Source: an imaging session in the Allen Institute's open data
# One picture, different cells: eye position helps decide which neurons answer in mouse visual cortex

A neuron in this mouse's primary visual cortex ignores six flashes of a photograph. The eye jumps sideways, and the neuron answers the next three flashes vigorously. The eye jumps back, and the neuron falls silent. Nothing on the screen has changed.

Such switching was common in this session. Eight familiar pictures were carried largely by a handful of excitatory cells, and in most of them horizontal eye position predicted the response better than running, pupil size or recent stimulus history. The cells also lost more than half of their response when the mouse stopped to drink. And they clearly signalled three pictures that the mouse usually failed to report. All of this comes from one patch of cortex, in one mouse, on one day.

## The circuit and the experiment

Excitatory cells in layer 2/3 of primary visual cortex (V1) receive visual input largely through layer 4 and pass it on to higher visual areas. Each has a receptive field, a small region of the retina in which the right pattern drives it. Local inhibitory cells keep their firing sparse and help adjust it to the animal's state.

The Allen Institute imaged 221 of these cells, 175 µm deep, in a patch about 350 by 400 µm in a four-month-old male. The cells contained GCaMP6f, which brightens when they fire, and were found by their activity, so wholly silent cells are not counted. Responses below are percentage increases in brightness, and a "transient" is a brief brightening well above noise, probably a burst of spikes. The neuropil, the mesh of axons and dendrites between cell bodies, gives a separate, pooled measure of local activity. Its glow has been subtracted from the cells' signals.

For an hour, pictures flashed for 250 ms every 750 ms. One picture repeated until another replaced it, and licking within 750 ms of the change earned water. Occasionally a flash was left out. The mouse had seen these pictures in 14 earlier sessions. Five minutes of grey screen came before and after the task, and ten showings of a 30-second film ended the session.

This mouse was a runner. Head-fixed on a disc, it moved for 93% of the task, averaged 28 cm/s and braked to lick. It reported 118 of 267 changes in time, with a slow median reaction of 0.58 s, and responded to only 1 of 39 sham changes, although it often licked prematurely. It made about 14 saccades (rapid eye movements) a minute, and its eye tended to sit to one side during fast running and to the other when it slowed. The median saccade moved the pupil by 12% of its own width, roughly 4 to 7 degrees if the pupil is about a millimetre across.

## 1. Fifteen cells do much of the work

The median cell produced one transient every two and a half minutes during the task. Only 47 cells (21%) responded repeatably to a picture by more than 1%. Fifteen of these were strong responders, averaging 5 to 27%, and they produced 44% of all transients in the task.

Nearly every strong cell belonged to one picture: its second-best picture typically drew 6% of its best response. Thirteen reached half their peak 70 to 150 ms after the picture appeared, and two responded when it disappeared. Cells preferring the same picture lay no closer together than other responsive cells.

A single flash could be identified from the population 86% of the time, against 12.5% by chance. The best cell for each picture, eight in all, achieved 72%. The 174 cells below the response criterion still achieved 45% together, so they were not empty of information.

This much agrees with other work. A few highly responsive V1 cells suffice to represent a natural image (Yoshida and Ohki, 2020), and familiar pictures recruit fewer, more selective cells than new ones (Garrett et al., 2020). Selective input combined with a high firing threshold is the likely cause.

## 2. Eye position selects among the responding cells

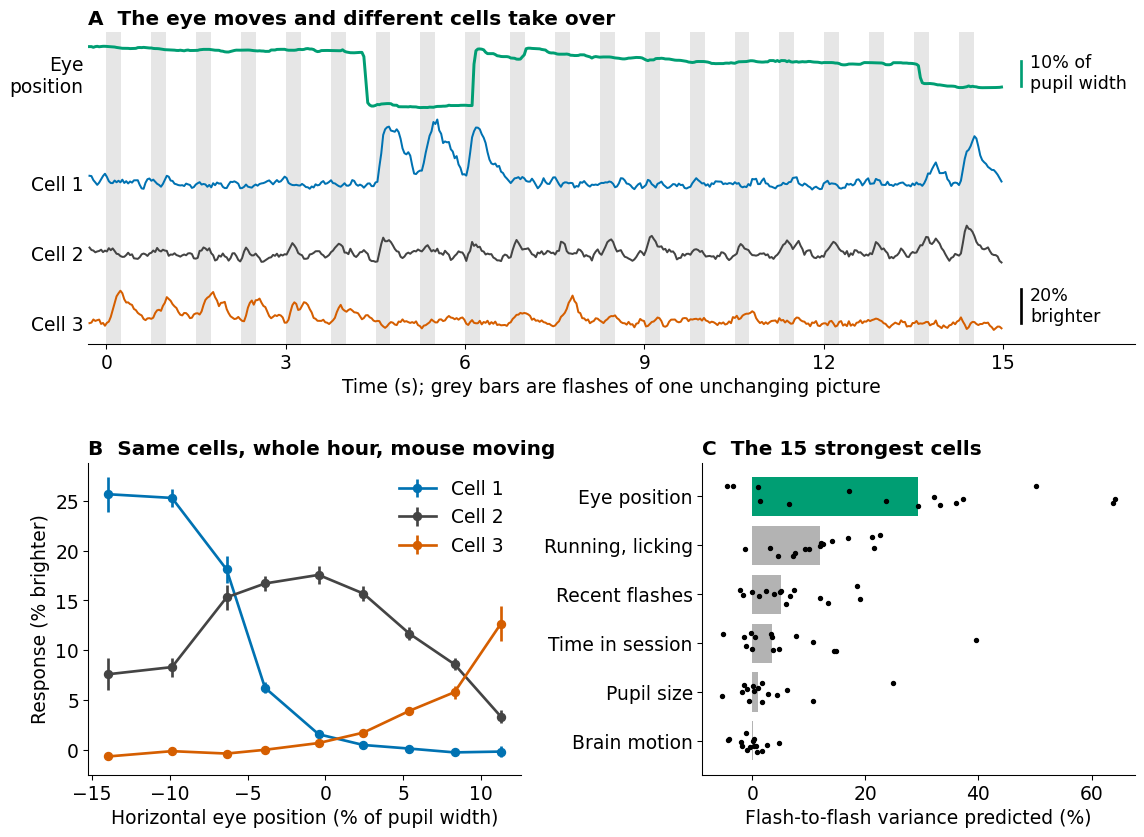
The figure shows three cells that prefer the same picture, in a stretch chosen for clarity (A) and over the whole hour (B). One responds with the eye to one side, one with it central, and one with it to the other side. The first cell's response falls from 25% to under 2% over a distance smaller than a typical saccade.

Eye position significantly affected 40 of the 47 responsive cells. In the 15 strong cells it predicted a median 29% of the flash-to-flash variance on held-out trials, and up to 64% (C). Running and licking predicted 12%, the recent sequence of flashes 5%, time in the session 4%, pupil size 1% and sideways brain motion almost none. Together these variables predicted 55%, so much of what looks like noise in these cells is orderly.

Although eye position and speed were correlated (0.49), running does not explain the effect. Eye position still predicted 27% of the variance during fast running alone. Nor can a general rise in excitability push cells in opposite directions: 27 of the affected cells leaned to one side and 13 to the other. The dependence was not universal, however. For the three strong cells that preferred one particular picture, eye position alone predicted almost nothing.

The population code shifted accordingly. With the eye in one outer third of its positions, there were 32 pairings of a cell with a picture that drove it by more than 3%. In the opposite third there were 20, and only 13 were common to both. A readout of picture identity learned on one side was 86 to 87% correct on that side, but only 55 to 61% correct on the other. The pictures were not confused with one another, though: a single readout learned across all eye positions was about 87% correct wherever the eye pointed.

The probable mechanism is simple. Moving the eye slides the picture across each receptive field, and a cell that needs an edge in just the right place loses it. The tolerant cells may have been viewing an extended feature, such as a horizontal contour. That is a guess, because receptive fields were not mapped, and an internal eye-position signal could also contribute.

## 3. A saccade switches cells within one flash and briefly amplifies them

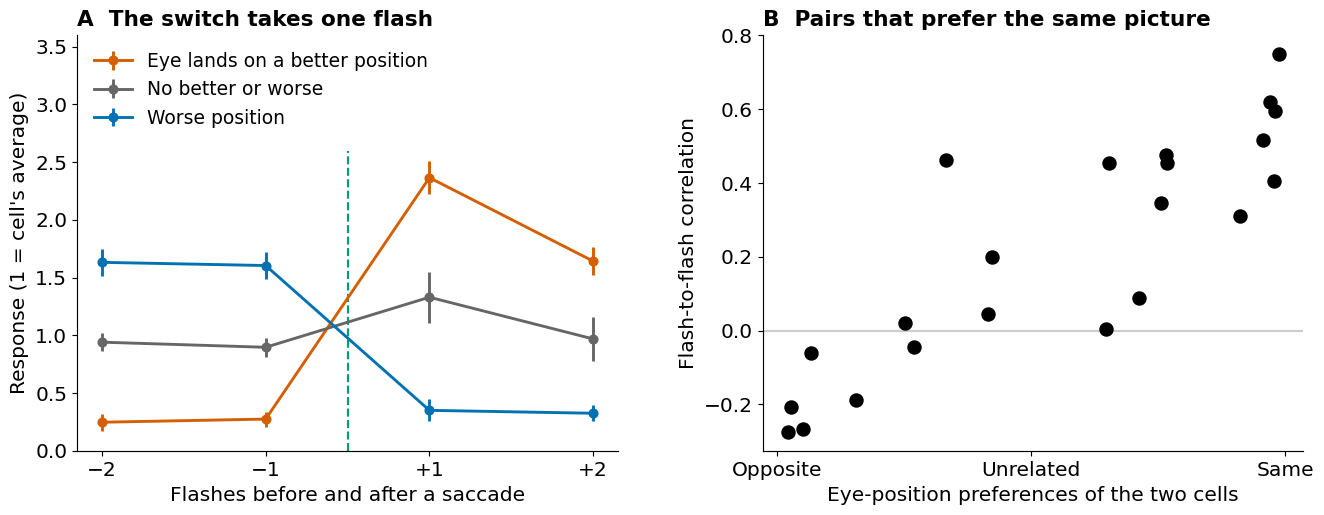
When a saccade carried the eye to a better position for a cell, its response jumped from 0.27 to 2.4 times its average on the very next flash, then settled at 1.6 (A). A saccade to a worse position cut the response from 1.6 to 0.35. Neither change began before the eye moved.

The overshoot was a separate effect. In the running mouse, the first flash after a saccade evoked 1.35 times the response expected for the new eye position (95% interval 1.24 to 1.45). A real picture change evoked 1.84 times the expected response. A saccade thus produced about 40% of the extra response that marks a change. Most of these saccades came as the mouse sped up, but the overshoot also appeared at steady speed.

The overshoot was about as large in cells for which the new position was no better (1.37-fold) as in cells newly switched on (1.44-fold). In both cases the shifted picture may simply reach rested synapses. But saccades on a plain grey screen also brightened the neuropil by 0.5%, half as much as a picture flash, although only one cell body responded significantly. Mouse V1 is known to receive a non-visual saccade signal from the pulvinar, a thalamic nucleus (Miura and Scanziani, 2022). Such an input could raise the cells' gain for a moment, but moving screen edges and tissue motion remain possible sources of the grey-screen signal.

The mouse seldom mistook its own saccades for changes. While running, it licked after 9% of repeats that followed a saccade, 5% of other repeats and 57% of real changes. Downstream circuits therefore cannot be treating every turnover of active cells in this patch as a new picture.

## 4. Cells that share a picture and an eye position fluctuate together

Across all pairs of cells, fluctuations around the average picture response were barely correlated. The mean was below 0.01, or 0.07 with most of the neuropil glow left in; removing that glow also removes any activity that the whole patch truly shares. Among 22 pairs of well-driven cells that preferred the same picture, the mean was 0.21, with a range from −0.27 to 0.75.

Eye position accounts for much of that range (panel B above). Pairs with similar eye-position preferences averaged 0.42, and pairs with opposed preferences averaged −0.03. With the effect of eye position removed, the two groups converged to 0.28 and 0.14. Cells that appear to compete can simply be looking for the picture in different places.

Eye position did not explain the average correlation, which fell to 0.10 only when running, stimulus history and the other variables were also removed. Two pairs, about 150 and 325 µm apart, still correlated at about 0.4 or more, too far apart for light from one cell to contaminate the other. They may share input or excite each other, or they may register eye movements finer than the camera could.

## 5. The dip after a change follows the mouse's behaviour

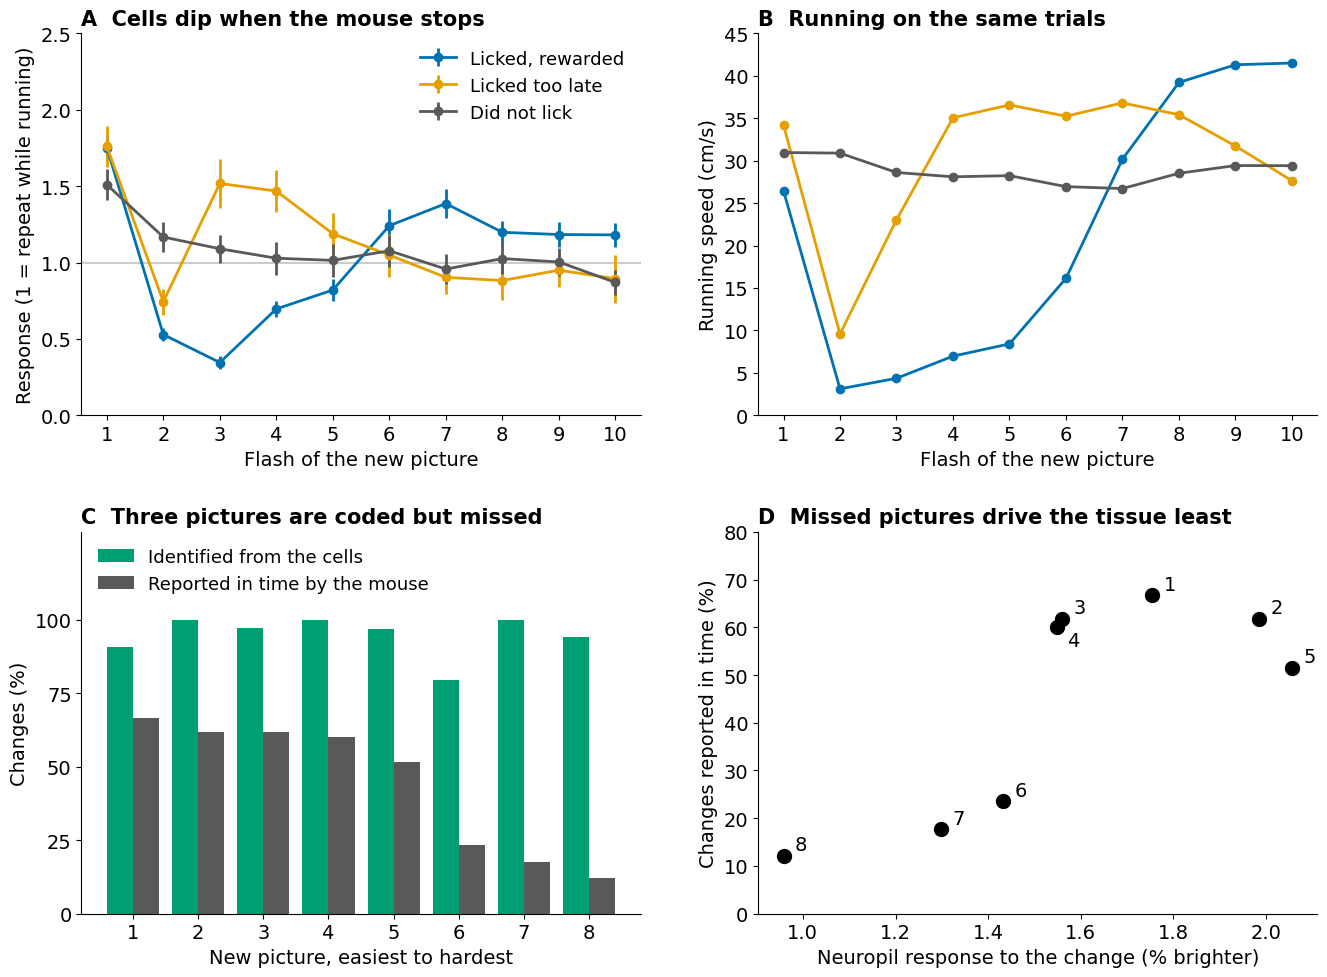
In 22 well-driven cells that responded to picture onset, the first flash of a new picture evoked 1.7 times the response to a late repeat during running. The flash after an omission evoked 1.5 times, although the picture was the same. Both fit recovery from adaptation, and depressing synapses have been proposed as the memory that this task requires (Hu et al., 2021).

What came next depended on the mouse (A, B). When it braked and drank, the second and third flashes evoked only 0.53 and 0.35 of the usual repeat response. All 22 cells dipped, and they recovered by the sixth flash as the mouse sped up. When it ran on without licking, the same flashes evoked 1.17 and 1.09. When it licked too late, got nothing and set off again, the response dipped for one flash and rebounded to 1.5. Pooling these trials would make adaptation look much deeper than it is.

The dip survived allowance for eye position, and the eye stayed open. The brain shifted by a few micrometres, but the cells' resting brightness barely changed. Braking, licking and reward came together, and responses began recovering while the mouse was still slow and still licking. Stopping probably contributes. Late in the session, standing still without licking roughly halved responses, even at matched eye positions, whereas moderate and fast running gave the same response. Yet the neuropil response fell to about a quarter at the start of drinking and hardly fell during quiet standing. Braking, licking or reward may therefore add a suppression of its own.

Locomotion is known to raise the gain of V1 excitatory cells, although the role of inhibitory cells in this is disputed (Pakan et al., 2016). Withdrawal of that gain probably explains part of the dip. A wide pupil did not guarantee large responses: between the first and last quarter-hour, the pupil during running widened by 16% while responses fell by 35%. Habituation, satiety, a gradual sideways drift of the eye and a slow change of focus may all contribute.

## 6. The cells signal pictures that the mouse misses

The mouse reported 60% of changes to five of the pictures, but only 18% of changes to the other three (C). Counting late licks widened the gap, to 81% against 31%. The same three were hardest in both halves of the session, although overall success fell from 53% to 20% in the last quarter-hour. Yet the cells identified the new picture on 97% of easy changes and 91% of hard ones. They identified it on 92% of the changes that drew no lick at all.

The hard pictures tended to drive the tissue less. Their neuropil responses averaged 1.2% against 1.7%, and this response correlated with the mouse's success across the eight pictures (0.77; D). The evidence is only suggestive. There are just eight points, and this was the best of four measures of activity. Earlier or longer stretches of the neuropil response gave weaker, non-significant relations (0.5 to 0.6), as did the summed response of the responsive cell bodies (0.55).

For a given picture, the cells said little about the coming choice. Their response in the first 200 ms was about 19% larger when the mouse went on to lick. That difference shrank to 1%, with a standard error of 8%, once time in the session, speed and eye position were taken into account.

One guess is that the mouse responds to a surge in total activity across visual cortex and makes little use of which cells are active, although this patch gave no trial-by-trial sign of it. Such a rule would tolerate the reshuffling caused by saccades, at the cost of missing pictures that drive the cortex weakly.

## 7. The film wakes cells that the task left quiet

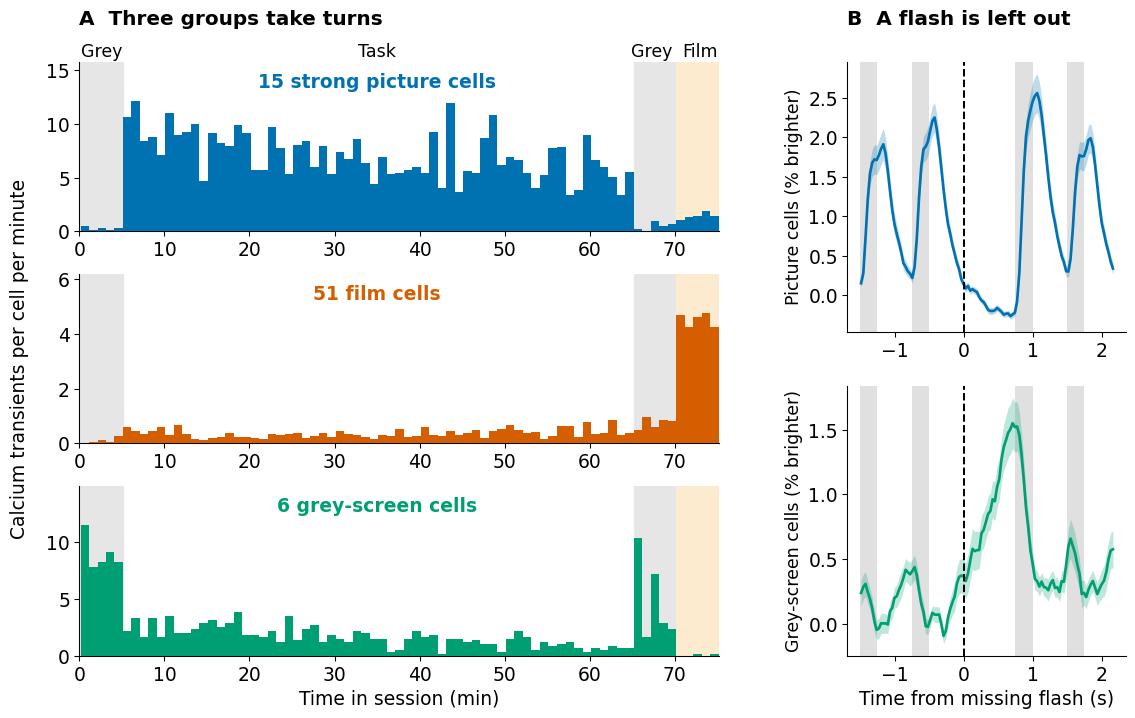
At their best moment in the film, 59 cells responded repeatably by more than 5%, about four times as many as for the pictures. Only three were also strong picture cells, close to the four expected by chance. Strong responsiveness was therefore a match between cell and stimulus, with no sign of a generally excitable class.

Fifty-one of the film cells had no picture response. They went from 0.4 transients a minute in the task to 4.5 in the film (A). The mouse mostly sat still for the film, but stillness during the task raised their rate only to 0.7. Slow drift into focus cannot explain so abrupt a jump either, since they produced only 0.75 a minute on the grey screen just beforehand.

The film's main advantage was variety: hundreds of frames give many more chances to match a selective cell. Eight evenly spaced moments of the film drove only about 19 cells above 5%, close to the 15 driven by eight pictures. The film also moved and was less rehearsed, but neither is needed to explain most of the gap. Even so, 89 cells (40%) responded by more than 1% to neither pictures nor film, or 40 cells (18%) if repeatable responses of any size count. Their preferred patterns may simply never have appeared.

## 8. The cells that answer a missing flash prefer a blank screen

When a flash was omitted, the picture cells stayed silent (B). Six other cells, none driven by pictures or film, became more active. Their average climbed to about 1.6% some 0.7 s after the missing flash was due, and collapsed when the next picture arrived. The smooth ramp is an average of occasional events, since each cell produced a transient on only about one omission in ten.

This resembles a signal of violated expectation. But the same six were among the eight most active cells on the opening grey screen, before any flash had appeared that day. They produced 9 transients a minute then, 1.7 during the task and 0.07 during the film, which left no blank gaps. Late in an omission they merely returned to their grey-screen rate of about 9 a minute.

The simplest reading is that visual patterns inhibit these cells, and an omission gives them longer to escape. A class of inhibitory cells, the VIP cells, shows similar ramps in this task (Garrett et al., 2020) and might release them by suppressing other inhibitory cells. That link is untested here, but the ramp in these six cells can be explained without any prediction of the next flash.

## What this patch of cortex passes on

Even for thoroughly familiar pictures, the set of cells that answered was not fixed. The picture and its position on the retina together appear to select a few cells. Recent flashes, saccades and locomotion then scale their responses up or down. Yet because each strong cell kept largely to one picture, this small patch held enough to tell the eight apart across eye movements. A downstream cell could do so by pooling cells that prefer the same picture at different eye positions. Whether the mouse uses that information is another matter, since it missed many changes that these cells reported clearly.

